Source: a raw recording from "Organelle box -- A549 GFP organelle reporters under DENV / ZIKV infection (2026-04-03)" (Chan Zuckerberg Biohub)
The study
Live A549 human lung adenocarcinoma cells, each well carrying one GFP-tagged organelle marker, were imaged in 3D by spinning-disk confocal every 6 h in two uninfected wells, a Dengue-virus well and a Zika-virus well. The collection surveys organelle reporters and cell appearance across these conditions; nobody chose this field for what it shows.

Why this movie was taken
It is one of nine Zika-well (D4) fields with this marker, for comparison with Dengue well C4 and uninfected wells A4 and B4. Left, grey: GFP-tagged RPL36, a ribosome marker, as a maximum projection that may not span the whole cell depth (gamma 0.7, fixed contrast, brightest parts can saturate). Right, grey: label-free phase, one plane. Scale 0.352 µm per pixel. Four frames, at 0, 6, 12 and 18 h after the first; filming began a few hours after virus addition, exact delay and dose not given. No channel reports which cells are infected. Cells can move, divide or detach unseen between frames. Bleaching, drift and focus are uncorrected; fields of one well may overlap and are not independent replicates.

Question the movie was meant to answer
In a well given Zika virus, do the distribution or brightness of the RPL36 signal, or the shape, number and texture of the cells, change over 18 h, and in which cells?

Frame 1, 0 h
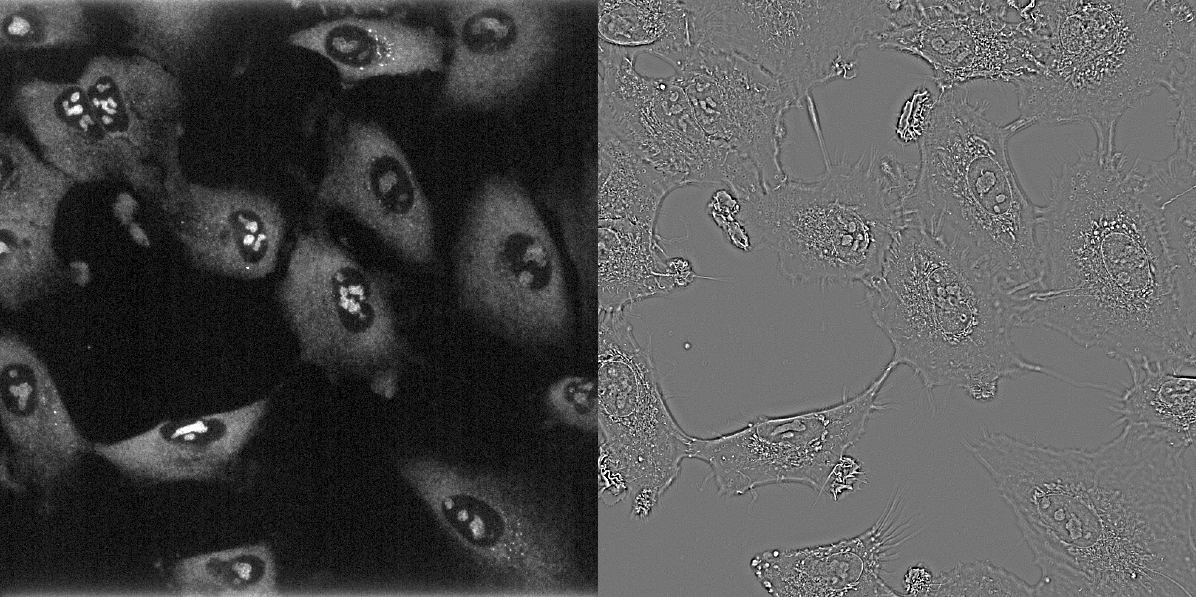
These A549 cells are making ribosomes, and GFP-RPL36 marks both ends of that process. RPL36, a large-subunit protein, is made in the cytoplasm, imported into the nucleus and built into pre-60S particles in the nucleolus, which are then exported to translate mRNA. The frame fits that cycle: nucleoli are brightest, matching the dense intranuclear bodies in phase, the nucleoplasm is dark, and the cytoplasm carries a diffuse signal expected of ribosomes, although unassembled tagged protein could contribute.

Zika, a positive-strand RNA virus, depends on these ribosomes, translating its genome at the ER and replicating in ER-derived membranes. In other work its capsid protein also reaches nucleoli. The experiment asks whether infection alters ribosome distribution, nucleoli or cell survival.

At this point most cells are flat, adherent and sub-confluent, joined by thin processes. Their nucleoli already differ: one spindle-shaped cell has a very bright, elongated nucleolus, while others have dimmer or multiple lobes, probably reflecting reporter level, biosynthetic activity or cell-cycle stage. Some cells, notably one at the upper edge, carry bright cytoplasmic puncta of unknown identity, perhaps lysosomes or aggregates. A few small, granular bodies are probably dead-cell remnants. None of this identifies infected cells, and virus was already added, so this is not a pre-infection baseline.

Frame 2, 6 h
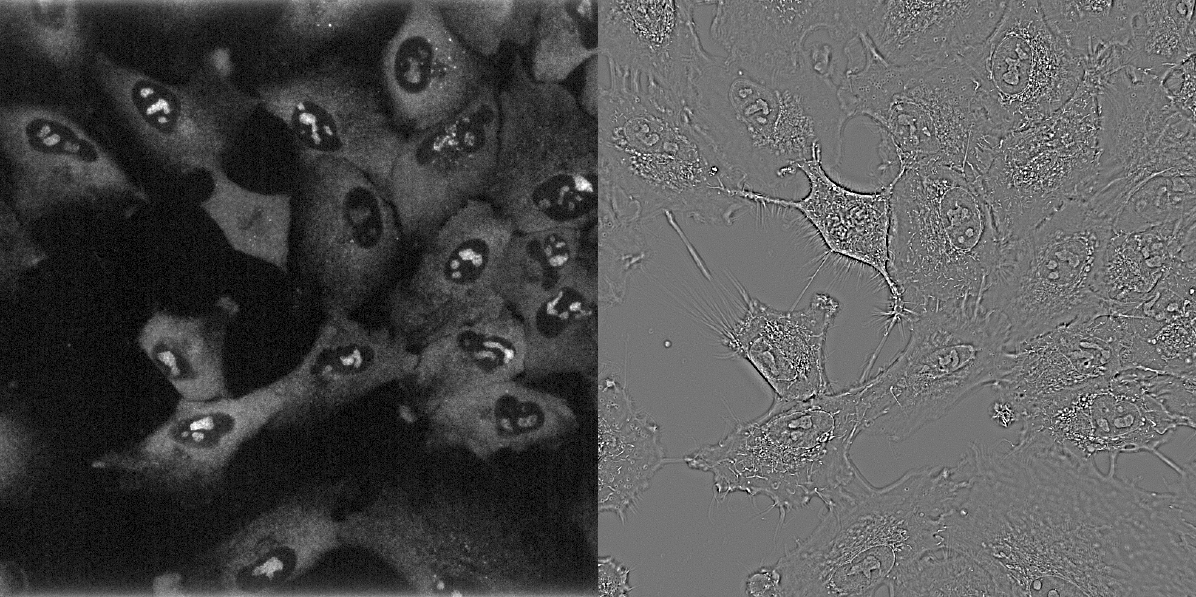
At least one cell now appears to be dividing, which interrupts its ribosome production. Its RPL36 signal fills the cell evenly, with no dark nucleus or bright nucleoli, only a thin dark bar about 10 µm long that is probably the metaphase chromosome plate excluding ribosomes. In phase, the body has contracted and left long processes attached, though it is not fully rounded; contracted cells with the same even signal and faint dark bars or patches also occur in the uninfected wells. In other work, CDK1 helps shut off rRNA transcription at mitosis and many nucleolar proteins disperse into the cytoplasm [PMC4449194]. Loss of nucleoli here therefore need not mean viral damage.

A cell farther toward the crowded side has small RPL36 fragments within a large, lobed, still-dark nucleus. It could be entering or leaving mitosis, have failed an earlier division, or have nucleolar stress; one frame cannot decide.

Most other cells keep compact or lobed nucleoli and diffuse cytoplasmic signal, so ribosome distribution shows no field-wide change. More cells crowd one side. Specks on the bare substrate moved together by only about 7 µm and the bright spindle cell kept its place, so the crowding comes from cells migrating, spreading or dividing rather than from a moved field. Nothing identifies infection.

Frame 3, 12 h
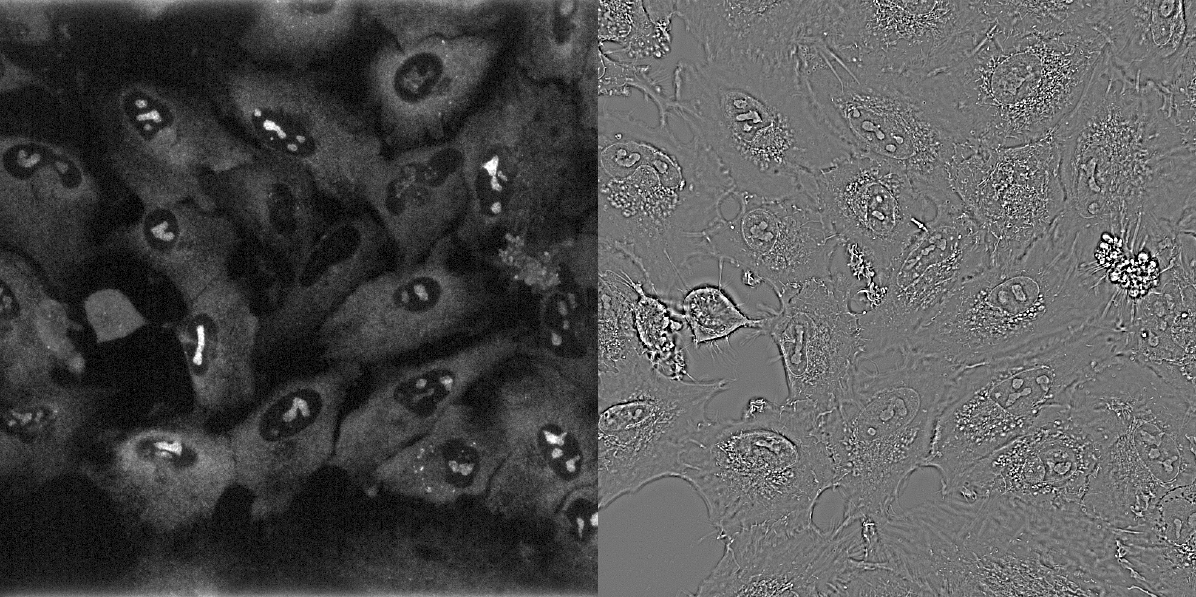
The monolayer is spreading and losing a few cells, while most survivors keep building ribosomes. Cells have moved or flattened into most of the open space seen at 6 h, and most still show bright nucleoli in dark nuclei and diffuse cytoplasmic RPL36.

On the crowded side, one cell has probably died by apoptosis: a cluster of refractile blebs retains granular RPL36, as expected when fragments package cytoplasm. A second granular, contracted body lies beside the remaining gap. Zika can kill cells, but uninfected cultures also shed them.

Next to that body, a compact cell with processes has even RPL36 and no visible nucleus or nucleolus. It is probably in mitosis, since rounded cells with this look also occur in an uninfected well, but without a chromosome bar early death is possible. The 6 h dividing cell cannot be traced to daughters.

The cell with fragmented nucleolar RPL36 at 6 h is probably the lobed one still there now, with the same outline and dimmer fragments. Six hours is too long for ordinary entry into or exit from mitosis, which favours a lasting nuclear defect, such as a failed division, or nucleolar stress.

Nucleoli range from a bright rod to dim lobes, much as before. Two dim cells near the centre go further: phase shows nucleoli there, yet they hold almost no RPL36. They may simply express little reporter, so this does not mark infection.

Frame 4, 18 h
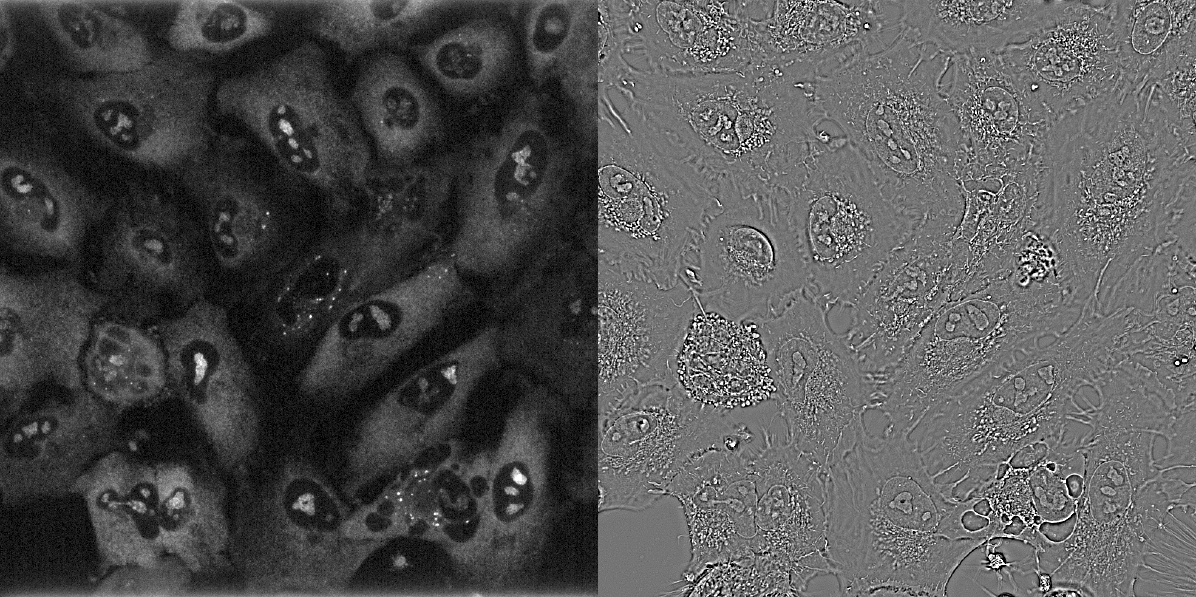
Most cells keep making ribosomes, with bright nucleoli in dark nuclei, but a few now look stressed. The clearest is near the lower edge: a cell that already carried RPL36 puncta at 12 h, probably the same one, has acquired large rounded vacuoles, some about 10 µm across, that exclude RPL36 and appear as clear bubbles in phase. In other work Zika can drive ER-derived vacuolation [PMC6971992], but swollen endosomes or general stress could look similar. The lobed cell with fragmented nucleolar RPL36 is probably still present, dimmer, with clear pockets beside its nucleus. A dim cell near the centre now has puncta around its nucleus; aggregates or lysosomal uptake are possible.

The compact cell in the gap has probably become the larger rounded, granular one there, with patchy RPL36 and several dark pockets, although the granular body beside it at 12 h is another candidate. If the match is right, mitosis did not end in two normal daughters, which suggests failed division or early death.

The bright lower-left cell has probably divided: two equally bright cells abut there. One has a lobed nucleus with a nucleolar strand between lobes, perhaps from faulty chromosome segregation.

Lobed nuclei and RPL36 puncta also occur in the uninfected wells, so neither points to Zika. Without an infection marker, none of these changes can be assigned to the virus.

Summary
A549 cells import RPL36 into the nucleus, build it into pre-60S particles in nucleoli, and export these for translation. Zika needs those ribosomes but brings its own replication machinery, so cells may keep making ribosomes during infection. GFP-RPL36 shows where the protein accumulates, not how fast ribosomes are made.

At 0 h, flat, sub-confluent cells had bright nucleoli, dark nucleoplasm and diffuse cytoplasmic signal, and this layout persisted in most cells through 18 h. At 6 h one cell had probably entered mitosis, losing its nucleoli around a dark, plate-like bar, and another held fragmented nucleolar RPL36 in a lobed nucleus that probably persisted to 18 h. By 12 h cells had filled much of the open space, one had probably died into refractile blebs, and a compact cell with even RPL36 stood in the gap. By 18 h that cell had probably become rounded and granular, a punctate cell was vacuolated, and a dim cell carried perinuclear puncta. A bright pair had probably arisen by division. Stress and death stayed local while the layer kept filling in.

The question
This movie answers partly: it describes changes in individual cells but cannot attribute them to Zika. RPL36 kept the same distribution in most cells. Nucleolar brightness in hand-picked nuclei fell to roughly half its starting median by 18 h, but the ranges overlap, the cells present changed, and bleaching, focus and projection depth are uncorrected; no matched control value was obtained, so this is not evidence of less ribosome production. Cell coverage rose from about three quarters to nearly all of the field. The field moved only about 7 µm between 0 and 6 h, so the early filling in reflects spreading, migration and division, and uninfected wells filled in too. Texture changed in a few cells: blebs at 12 h, then a granular round cell, vacuoles and puncta at 18 h. In three uninfected fields, mitosis-like cells, puncta and lobed nuclei all occur, whereas comparable refractile blebbed clusters were not seen at 12 or 18 h. One other Zika field has such clusters at 18 h and another has little, so death may be more frequent in the Zika well, but too few fields were compared and no frame identifies infected cells.

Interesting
1. The vacuolated cell probably already had RPL36 puncta at 12 h, before large vacuoles appeared at 18 h. Puncta could reflect lysosomal uptake or aggregation preceding ER or endosomal swelling. Against a necessary link, an uninfected cell stayed full of puncta for 18 h without such vacuoles. The vacuoles are clear; the order rests on one probable match. Test with ER and lysosome markers, Zika NS3 or dsRNA staining, and 30-minute imaging, including uninfected wells.

2. The dim central cell had little nucleolar RPL36 at 12 h and, if correctly matched, perinuclear puncta at 18 h, while phase showed nucleolus-like bodies both times. It may simply express little reporter, or have redirected RPL36 to degradation. Confidence is low. Test with fibrillarin and LAMP1 staining, nascent-rRNA labelling and autophagy inhibition.

3. Two nuclei suggest faulty division: the lobed one in the bright 18 h pair, with a nucleolar strand between lobes, and the lobed one with fragmented nucleoli from 6 h on. Incomplete segregation of nucleolus-bearing chromosomes is possible, but so are natural lobing, a multinucleate cell or nucleolar stress. An uninfected well has a similar lobed pair at 18 h, so this may be ordinary A549 behaviour. Test with DNA and membrane labels, rDNA FISH and rapid imaging, comparing rates between infected and uninfected wells.

